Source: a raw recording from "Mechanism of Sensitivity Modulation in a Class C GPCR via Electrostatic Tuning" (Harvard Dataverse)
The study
The authors use single-molecule FRET to study the mouse calcium-sensing receptor (CaSR), a dimeric class C GPCR. Receptors carrying an unnatural amino acid at residue 451, on the upper lobe of the Venus flytrap domain, were click-labelled with a mixture of Cy3 (donor) and Cy5 (acceptor) on HEK293T cells, solubilised in detergent and tethered to a coverslip. No cells are in view.

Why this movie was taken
It is the ligand-free control (3 mM EDTA, Ca2+-free) among four sample recordings, one field each; the others are 5 mM L-Trp, 10 mM Ca2+, and both. No addition during the movie is recorded. TIRF, 100x, donor excitation (inferred). Panels show one area: left donor (green), middle acceptor (magenta), right merge. An isolated spot is typically one receptor; not all carry both dyes. More acceptor relative to donor means closer dyes, but bleaching and blinking also change brightness. The 300 frames are each the mean of 3 raw frames, from the first 900 of 4451; about 90 ms per frame, 27 s in all, if the paper's default exposure applies. Pixel size unknown. Cropped, smoothed, background-subtracted; fixed contrast, acceptor displayed 2.4x brighter. No correction for bleaching, drift or donor leakage.

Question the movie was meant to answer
Without Ca2+ or added ligand, what donor and acceptor signals do individual receptors give, and do they change over time?

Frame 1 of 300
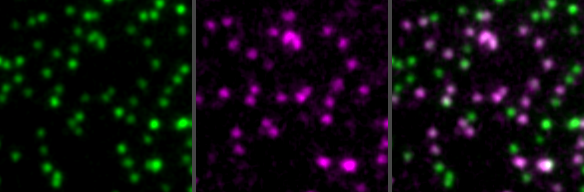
Each spot is probably one calcium-sensing receptor, a dimer removed from its cell and held on glass. In the body, CaSR lets parathyroid and kidney cells sense extracellular Ca2+. From other work, each subunit has a bilobed Venus flytrap joined by a cysteine-rich domain to seven transmembrane helices. Ca2+ and amino acids such as L-Trp favour flytrap closure and a tighter dimer interface, which leads to G-protein activation. Here one dye sits on the upper lobe of each flytrap, so Cy3-to-Cy5 energy transfer reports the spacing between the two subunits' lobes. EDTA strips away Ca2+, so the movie asks what the unliganded receptor does on its own.

In this opening frame the receptors fall into different classes. Many show Cy3 with little or no Cy5, as expected for dimers that drew two donors, lack a working acceptor, or hold their dyes far apart. Others give clear Cy5 emission with weaker Cy3; under donor excitation, this indicates energy transfer in dimers carrying both dyes. So even without ligand, some receptors bring their upper lobes within FRET range. The brightest, elongated patches are probably neighbouring receptors that overlap. The boosted Cy5 display precludes judging efficiency by eye, and one frame cannot separate conformation from labelling.

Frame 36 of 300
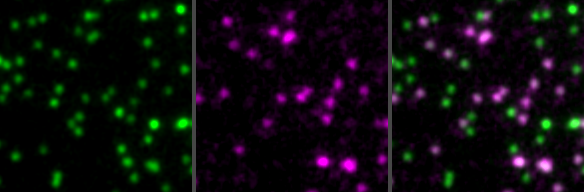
Over these roughly 3 s, assuming the default exposure, the receptors lose dyes one by one, while most FRET-active dimers keep a Cy5 signal that only flickers. Six dimers trade Cy5 for Cy3, including one in each of two close pairs left of centre, and their Cy3 rises about 1.5- to 2-fold. That opposite change confirms energy was passing between dyes within those dimers, and it shows the receptor is still tethered. The likeliest cause is Cy5 bleaching or entering a dark state, since the loss is near complete and has not reversed so far. Lobes moving far apart would look similar, so single losses cannot settle it.

Two of these dimers then go dark in Cy3 as well, as sequential bleaching predicts. Others lose both signals, consistent with donor bleaching or detachment. At least eight Cy3-only receptors also vanish, so donors fail about as often as acceptors, and two more dim sharply and recover within about half a second, as donor blinking would produce. The large Cy5 patch loses one part while the rest persists, supporting overlapping receptors. No coordinated conformational shift is evident, though small or fast lobe motions could be hidden by averaging.

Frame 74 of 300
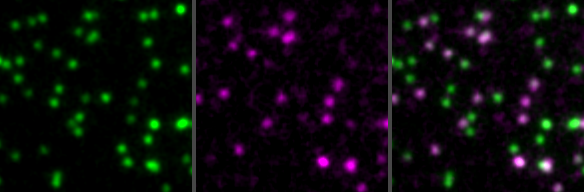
The unliganded receptors are still losing fluorescence one at a time, in abrupt, unsynchronised steps, which fits independent dye photophysics better than a shared conformational change. In the central close pair, one receptor first loses Cy3 and Cy5 together, as donor bleaching or detachment would produce. Its neighbour keeps Cy5 for longer, then loses it as Cy3 rises. A receptor above and to the right of this pair makes the same exchange earlier, and neither has recovered Cy5. The bright patch at the bottom right hides another exchange: its left member loses Cy5 and gains Cy3 early on, while its partner keeps Cy5, so at least two FRET-active dimers overlap there. Cy5 bleaching is the likeliest cause in each, though lasting lobe separation is not excluded.

Several Cy3-only receptors also vanish, so donors are failing too. One unsteady Cy3-only receptor flares for about 1.4 s, then falls back, and its acceptor signal rises only as much as donor leakage predicts. That argues against a change in FRET; a second donor leaving a dark state or a labelled molecule briefly landing there is more likely.

Other receptors keep flickering Cy5, so some dimers hold their upper lobes within FRET range for seconds without ligand.

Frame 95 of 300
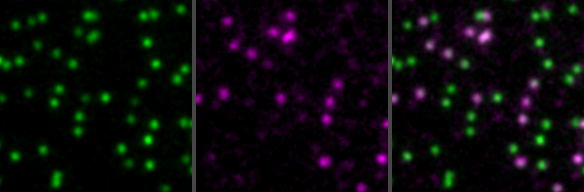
The unliganded receptors mostly keep losing dyes one at a time, and several Cy3-only spots now show their donor number. On the right side, a bright one drops to roughly half its Cy3 and holds there, with no Cy5 gain; the bright one at the upper right also halves. One of two Cy3 dyes on a dimer bleaching explains this well, although overlapping receptors could do the same.

A lower-left receptor loses Cy5 as its Cy3 rises, again probably acceptor bleaching, while one below and left of centre loses both dyes at the start. The two brightest Cy5 spots differ: one loses part of both signals and stays dimmer, while the other loses all its Cy5 and some Cy3, leaving a Cy3-only neighbour. Donor failure within clusters probably accounts for both.

The receptor by the lower right edge swings in Cy5, dimming, recovering and then rising to about twice its low level, while its weak Cy3 barely changes. Closer lobes should have dimmed Cy3 by a comparable amount, so changes in the acceptor's own brightness are likelier than lobe movement. One Cy3-only spot reappears at the right, exactly where a Cy3 receptor went dark within the first half second of the movie, so its donor has probably left a long dark state, although a new molecule landing is possible.

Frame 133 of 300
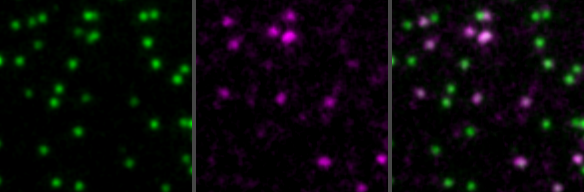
The unliganded receptors are still losing signal independently, but FRET-active ones now fail mostly by losing Cy3 and Cy5 together. Four show this, in succession: one right of centre and one at the left edge, then one at upper left, and finally the lower member of the right-hand column. None shows a Cy3 rise first, so donor bleaching or detachment is likelier than lobe separation, which should leave Cy3 bright. A faint Cy5 trace stays at the right-of-centre and upper-left sites, as a surviving acceptor excited directly would give, which favours donor bleaching there. At the right edge a receptor loses Cy5 while Cy3 strengthens by about 60%, as acceptor bleaching predicts.

Cy3-only spots also vanish, several within the first half second, including a very bright one at lower right. The upper-right one that had halved now loses an equal second step, as expected for two donors. The elongated lower-left pair loses its upper member, confirming two overlapping receptors. A Cy3 spot appears beside it, from donor recovery or new landing.

The receptor by the lower right edge briefly peaks in Cy5 and falls back with little change in Cy3, more like acceptor brightness than lobe movement. The other surviving Cy5 receptors, about half in the upper cluster, show no shared trend, so some dimers keep FRET without ligand while the observable population shrinks.

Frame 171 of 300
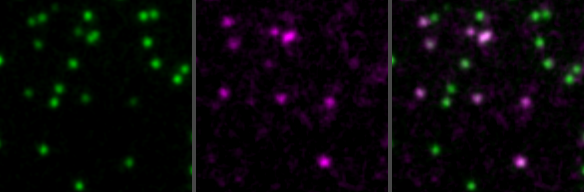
Dye loss continues to thin the unliganded population without any shared shift in the receptors still reporting. Three FRET-active receptors go dark in turn: the top one in the upper cluster, then one at the lower right edge, then one at the bottom right. Each loses Cy3 and Cy5 together, so donor bleaching or detachment again explains this better than the lobes moving apart. No clear Cy5-only loss occurs this time.

Six Cy3-only receptors vanish within about half a second of that last loss, three at the left and the others below centre, right of centre and at the right edge. Their neighbours hold steady and no dimming of the whole field accompanies them, so the bunching is probably coincidence among independent donor failures. The one right of centre passes through a dim frame, which a single loss within an averaged frame would give. The Cy3-only spot below centre has a faint companion that flickers on and off repeatedly beforehand and outlasts it briefly, as a blinking donor on an overlapping receptor would.

Eight Cy5 spots persist for roughly 3 s with only uneven flicker, so some dimers stay within FRET range without ligand, with no sustained switching visible at this averaging.

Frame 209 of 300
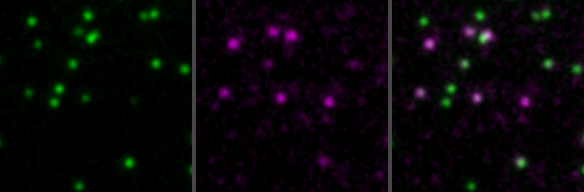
The receptors that lose FRET now do so by exchanging Cy5 for Cy3, the reverse of the joint losses that dominated the last two intervals. Three dimers show this in turn. One of the overlapping receptors in the upper cluster goes first, leaving a Cy3-rich spot beside a Cy5-positive neighbour. The one at upper left follows, and the bright one at the bottom right goes near the end. Each is still tethered with a working donor, so Cy5 bleaching or a dark state is likeliest, although lasting lobe separation would look similar. The faint Cy5 left at the bottom right exceeds donor leakage, but it lies slightly off the Cy3, toward where an overlapping partner lost its donor earlier. It is therefore probably that partner's surviving Cy5, excited directly.

Several Cy3-only receptors vanish independently, and one of the top-right pair drops to a lower, stable Cy3 level, as losing one of two donors would produce.

Six Cy5 receptors remain. The right-hand one dims to about half its earlier Cy3 with no gain in Cy5, so a donor change or a second, blinking Cy3 is likelier than closer lobes. One in the upper cluster begins to swing in Cy5 while its Cy3 holds, which likewise points to the acceptor rather than lobe movement.

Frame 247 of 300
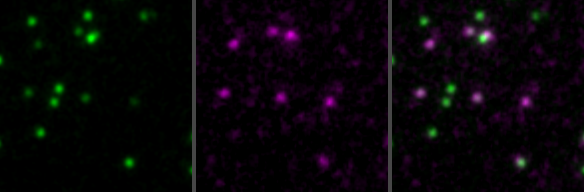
The unliganded receptors hold their remaining FRET over this interval: all six Cy5-positive dimers persist, with uneven flicker and no shared trend, so some keep their upper lobes within FRET range late into the recording. In the right-hand one, Cy3 roughly doubles in one step soon after the start, returning toward its earlier level, while Cy5 stays within its flicker. Lobes moving apart should have cost it clear Cy5, so a donor leaving a dim state, or a second Cy3 beside it, is likelier than a conformational change. One dimer in the upper cluster still swings in Cy5 without an opposite swing in Cy3, as acceptor brightness changes would produce.

The losses are among donor-dominated receptors. One left of the upper centre disappears first, then two on the right successively; the bottom one and most of one top-right partner's signal go last. Independent Cy3 bleaching or detachment fits. A steady Cy3-only spot appears at lower left early on, at the same place where a dimer went dark about 16 s before. That favours a donor recovering from a long dark state over a chance landing. The bottom-right receptor keeps bright Cy3 with its faint, slightly offset Cy5.

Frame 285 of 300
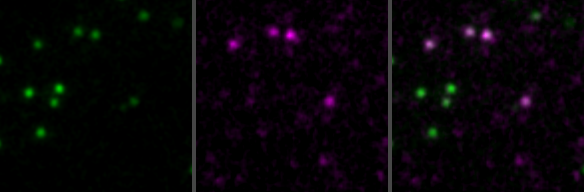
The remaining FRET-positive receptors fall from six to four, failing in two different ways within the first second or so. The left-hand dimer trades Cy5 for stronger, steady Cy3 with no recovery, most simply Cy5 bleaching, though lasting lobe separation remains possible. The one right of centre loses both signals, as donor bleaching or detachment would produce.

Around then, the Cy3-rich member of the overlapping upper pair vanishes while its Cy5-positive neighbour stays lit, confirming that these were separate receptors. The top-left Cy3 receptor also disappears, then the bottom-right one, and much later the top-centre one. A faint Cy3 spot appears at upper right, perhaps a recovering donor or a new landing.

When the bottom-right Cy3 disappears, the faint Cy5 there falls only by the amount donor leakage accounts for, and the rest stays. That donor was therefore no longer passing measurable energy to an acceptor, and the remaining light is probably a neighbouring Cy5 excited directly, or local background.

The three upper dimers and the right-hand one keep their Cy5, so without ligand some keep their upper lobes within FRET range almost to the end.

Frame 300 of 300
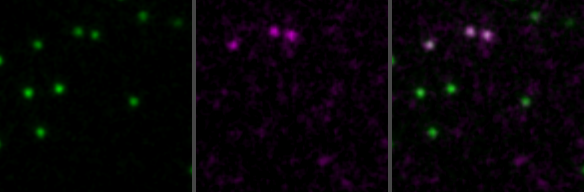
The right-hand dimer finally trades Cy5 for Cy3, leaving three FRET-positive receptors, all in the upper cluster. Its Cy5 falls to background within about two frames, under 0.3 s assuming the default exposure, while its Cy3 doubles from its dim level to near that of nearby Cy3-only receptors and stays there. That unmasking shows its donor had been losing about half its light to the acceptor, so its upper lobes lay within FRET range without ligand right up to the exchange. Cy5 bleaching is the simplest cause; the dim intermediate could be a single step averaged across raw frames, and lasting lobe separation is not excluded.

The lower member of the left-of-centre Cy3 pair disappears at the very end, from bleaching or detachment, while its neighbour stays lit.

Over the whole movie, unliganded receptors give varied donor and acceptor signals that change mainly by independent dye loss. No shared conformational shift appears, though fast or small lobe movements could be averaged out.

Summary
CaSR is a dimer that reports extracellular Ca2+. From other work, closing its flytraps and tightening the dimer interface leads to G-protein activation. Here Cy3 and Cy5 on the upper lobes report the spacing between subunits in single receptors stripped of Ca2+. At the start, dozens of receptors are lit: about half emit only Cy3, while the rest emit sensitised Cy5, so their dyes lie within FRET range. Over the next 27 s (assuming the default exposure) they lose signal one by one. To about 9 s, Cy5-to-Cy3 exchanges, most simply Cy5 bleaching, mix with joint losses of both dyes and many Cy3-only losses. From about 9 to 15 s, joint loss dominates (seven against one exchange), as donor bleaching or detachment predicts. Three more exchanges occur between about 15 and 19 s, and another at about 23 s. The right-hand dimer makes the last after about 26 s. Three FRET-positive dimers, all in the upper cluster, remain.

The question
The movie answers this partly. Without Ca2+ or ligand, individual receptors give either Cy3 alone or Cy5 with weaker Cy3 (frame 1). The signals do change, mainly through abrupt dye loss whose timing fits independent events, thinning the population through frames 74, 171 and 247 to frame 300. In thirteen exchanges, the donor had been dimmed by roughly 35–55% (median about 45%) before Cy5 failed, a rough transfer efficiency. Only Cy5-positive dimers can exchange, so wider dimers are missed. Bleaching explains the exchanges as well as lasting lobe separation does. No sustained reversible FRET switching is clear, although averaging could hide fast or small motions. EDTA-purified CaSR showed open-open, open-closed and closed-closed flytraps by cryo-EM, with leftover amino acid suspected in the closed ones (PMC8115157), so these receptors may not all be alike or empty. One field cannot show a ligand effect.

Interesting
1. Cy3 returns at sites that had gone dark. A lower-left dimer goes dark at about 3 s and Cy3 alone returns at about 19 s; a right-hand Cy3 receptor is dark from about 0.3 to 8.5 s. Both return at the same position to within measurement, suggesting donor dark states lasting many seconds, so some "losses" are not final. I am moderately confident, since another receptor could be captured by the same tether. Tracking all 4451 raw frames and imaging a dye-free surface during receptor washout would test this.

2. Sites that lose both dyes together tend to keep a faint Cy5 trace, about a tenth of their former Cy5, whereas most Cy3-only sites keep none. The acceptor, and so the receptor, has probably stayed while the donor failed, which favours donor bleaching over detachment. Confidence is moderate; alternating direct Cy5 excitation would decide.

3. Some Cy5 changes are not FRET changes. The lower-right-edge receptor (roughly 7–11 s) and one upper dimer (after about 15 s) swing up to twofold in Cy5 with little opposite change in Cy3, and the right-hand dimer halves and regains Cy3 (about 16–20 s) with steady Cy5. Dye brightness could therefore be mistaken for lobe motion. Confidence is moderate; acceptor lifetime or polarisation would help.

